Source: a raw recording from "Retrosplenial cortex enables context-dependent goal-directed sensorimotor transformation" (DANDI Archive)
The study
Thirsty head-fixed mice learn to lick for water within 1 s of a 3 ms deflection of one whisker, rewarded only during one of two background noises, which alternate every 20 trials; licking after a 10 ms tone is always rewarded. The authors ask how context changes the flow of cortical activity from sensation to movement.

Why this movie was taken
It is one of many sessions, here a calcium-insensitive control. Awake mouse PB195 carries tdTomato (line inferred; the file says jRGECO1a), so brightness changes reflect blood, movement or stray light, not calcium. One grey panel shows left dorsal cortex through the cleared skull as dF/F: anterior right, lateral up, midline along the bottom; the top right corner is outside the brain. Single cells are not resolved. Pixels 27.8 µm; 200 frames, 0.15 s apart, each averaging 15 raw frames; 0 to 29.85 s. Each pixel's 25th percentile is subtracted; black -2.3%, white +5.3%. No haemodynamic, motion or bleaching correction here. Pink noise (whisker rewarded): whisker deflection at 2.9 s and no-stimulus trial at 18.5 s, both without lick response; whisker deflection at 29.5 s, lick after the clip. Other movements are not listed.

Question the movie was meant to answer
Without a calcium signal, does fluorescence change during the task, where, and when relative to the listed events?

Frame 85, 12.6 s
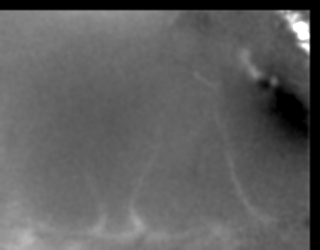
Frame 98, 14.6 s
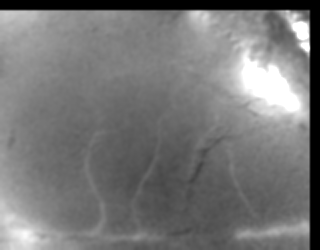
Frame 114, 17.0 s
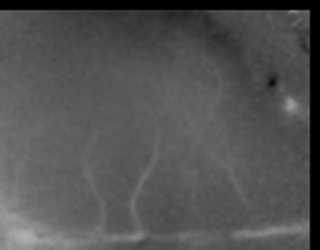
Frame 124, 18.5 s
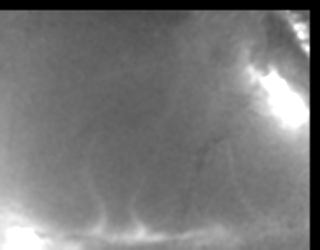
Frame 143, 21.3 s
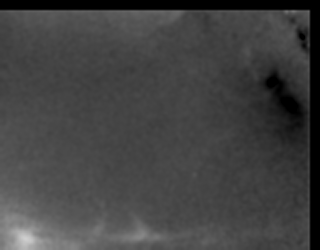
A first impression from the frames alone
An artery-like tree appears to run from one midline segment and often changes opposite to the veins. Seen: the branching vessel is dark while three veins are pale (7.7, 14.4, 18.8, 23.9, 26.4 s). At 18.8 s its dark course can be followed almost to the midline, just anterior to the middle vein's end. Near there the midline has a dark gap while its neighbours are bright (2.5 to 4.2 s), and it is relatively bright while its neighbours are dark (6.5 s). At 15.3 s a fine dark tree appears in the same sector. Established: anterior cerebral artery branches reach dorsal cortex over the medial edge. Inference: this may be an arterial territory with blood volume opposed to the draining veins, visible through tdTomato alone. The notes treated the vessel and midline separately. Paired dark and bright edges at 14.4 and 18.8 s, and a 0.15 s onset near 18.5 s, show that displacement contributes at least then.

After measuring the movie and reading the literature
Artery-like branch brightens less, not opposite to veins
A branching vessel in one control mouse seems to darken when neighbouring veins turn pale, but it actually brightens with them and with the tissue, only about 16% less than the tissue beside it, so the opposition is one of contrast.

The question was whether an artery-like tree in a calcium-insensitive mouse changes blood content in opposition to the veins around it. Vessel identity could not be tested: no raw F0, flow or reflectance data exist here.

The visible pattern is real. A branching vessel stands out dark at 7.65, 14.4, 18.75, 23.85 and 26.4 s while three veins stand out pale, and its contrast is anticorrelated with theirs (r -0.56 and -0.68). A control line also passed that shift test (-0.28), so the test alone is weak.

The opposition belongs to contrast, not to the vessel's brightness. The branch opposed its flanking tissue in 0 of 136 sizeable steps and the veins in 2 of 134. It follows its flanks with r 0.99 and slope 0.84; veins have 1.15-1.20. At 7.65 s the 'dark' vessel is at +1.37% against a median of +0.40%; its flank is at +1.60%. The upper branch's gain is below 1 in 3 of 3 sessions of this mouse, and in this movie lower than all 258 same-shaped lines elsewhere. The lower branch (0.91) is not outside that range.

A slow arterial dilation would give a lag and a gain that changes with speed. The branch shows neither: single 0.15 s steps give 0.84, slow changes 0.88, lagged terms 0.01, while simulated dilations clearly differ. An instantaneous opposed change proportional to tissue brightness would look identical, and this is not excluded. The leftover correlation with the veins is weakly negative in all three sessions, never significant. Veins are not perfectly fixed in gain: the middle vein's slow slope is 0.97 and fast slope 1.22.

Extra darkening at frames 92-99 and 126-127 coincides with a shift of the vessel profile, so displacement is likely there.

The territory also fails. The midline gap is unrelated to the branch after regression on neighbouring midline, and the fine tree at 15.3 s is a separate transient.

The cause of the shared change is untested. Its speed favours light, geometry or pressure over slow oxygenation. Early haemoglobin loss from draining veins during locomotion is published (PMC11931294), as are blood-driven changes in GFP controls (PMC12119086). The source passages read do not report vessels. What remains is one branch in one mouse that brightens less than tissue. The finding as written should score low.

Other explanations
1. Arterial blood volume opposed to veins (the reader's inference), about 12%. For: negative contrast correlation; non-significant negative residual in 3 of 3 sessions. Against: 0 of 136 opposed tissue steps and 2 of 134 vein steps; no lag or speed dependence. Not excluded: an instantaneous change proportional to tissue brightness, or a small dilation below detection.
2. Displacement alone, about 5% as the main cause. For: shifted profile, largest residuals at frames 92-99 and 126-127. Against: contrast anticorrelation remains after regression on branch displacement (-0.49, -0.65); frames 52, 160 and 177 fit the gain. It is the likely cause of the extra darkening at 14.4 and 18.75 s.
3. Stray light as the shared change, about 50% as a contributor. For: speed, strong edges. Against: added light should raise dF/F most in dark vessels, so a dark artery should exceed 1; the branch would need to be bright at baseline, untested without F0.
4. Neighbouring vein lifting the flank, about 3%. Against: each flank alone and the middle segment still give 0.78-0.86.

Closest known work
Nearest opened: PMC11931294, awake mouse, thinned skull, 2D optical imaging spectroscopy. Locomotion lowers total haemoglobin in large draining veins before arteries and tissue rise. Same: veins draining to the midline lose absorbance, vessel types differ. Differs: haemoglobin measured, locomotion tracked; here one tdTomato channel and no movement trace.
PMC12119086 (opened): calcium-independent GFP changes, attributed to vessel diameter and oxygenation, varying by region. Differs: no artery/vein gain map in the passages read.
PMC11177117 (abstract only): fluorescence plus 525/625 nm haemoglobin reflectance, the test missing here.
PMC7657412 (abstract only): separates vessel from cortex by low-frequency haemoglobin changes.
Left as new: only the below-tissue gain of one branch in one mouse, without a known cause.

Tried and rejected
PCA hinted at a separate branch component but mixes displacement and gain. Early masks were off-centre for two veins; corrected in a check. The vein-seed correlation map shares the tissue confound. Lag analysis gave 0 s in both 0.15 s/frame movies; the laser movie gave 0.1 s for the upper branch, and 0.6 s against the posterior vein alone, not relied on. PB196 seed correlations were inconsistent in rec_16214315, replaced by tissue-slope maps. My first submitted wording leaned on oxygenation and on fixed gain for all vessels; a check weakened both. A check failed on syntax.
Projection and averaging: no projection; left-hemisphere image through skull. The fifteen-frame averaging (0.15 s) can smear movement and hides heartbeat. dF/F with percentile subtraction, and display against brighter tissue, produces the apparent opposition.

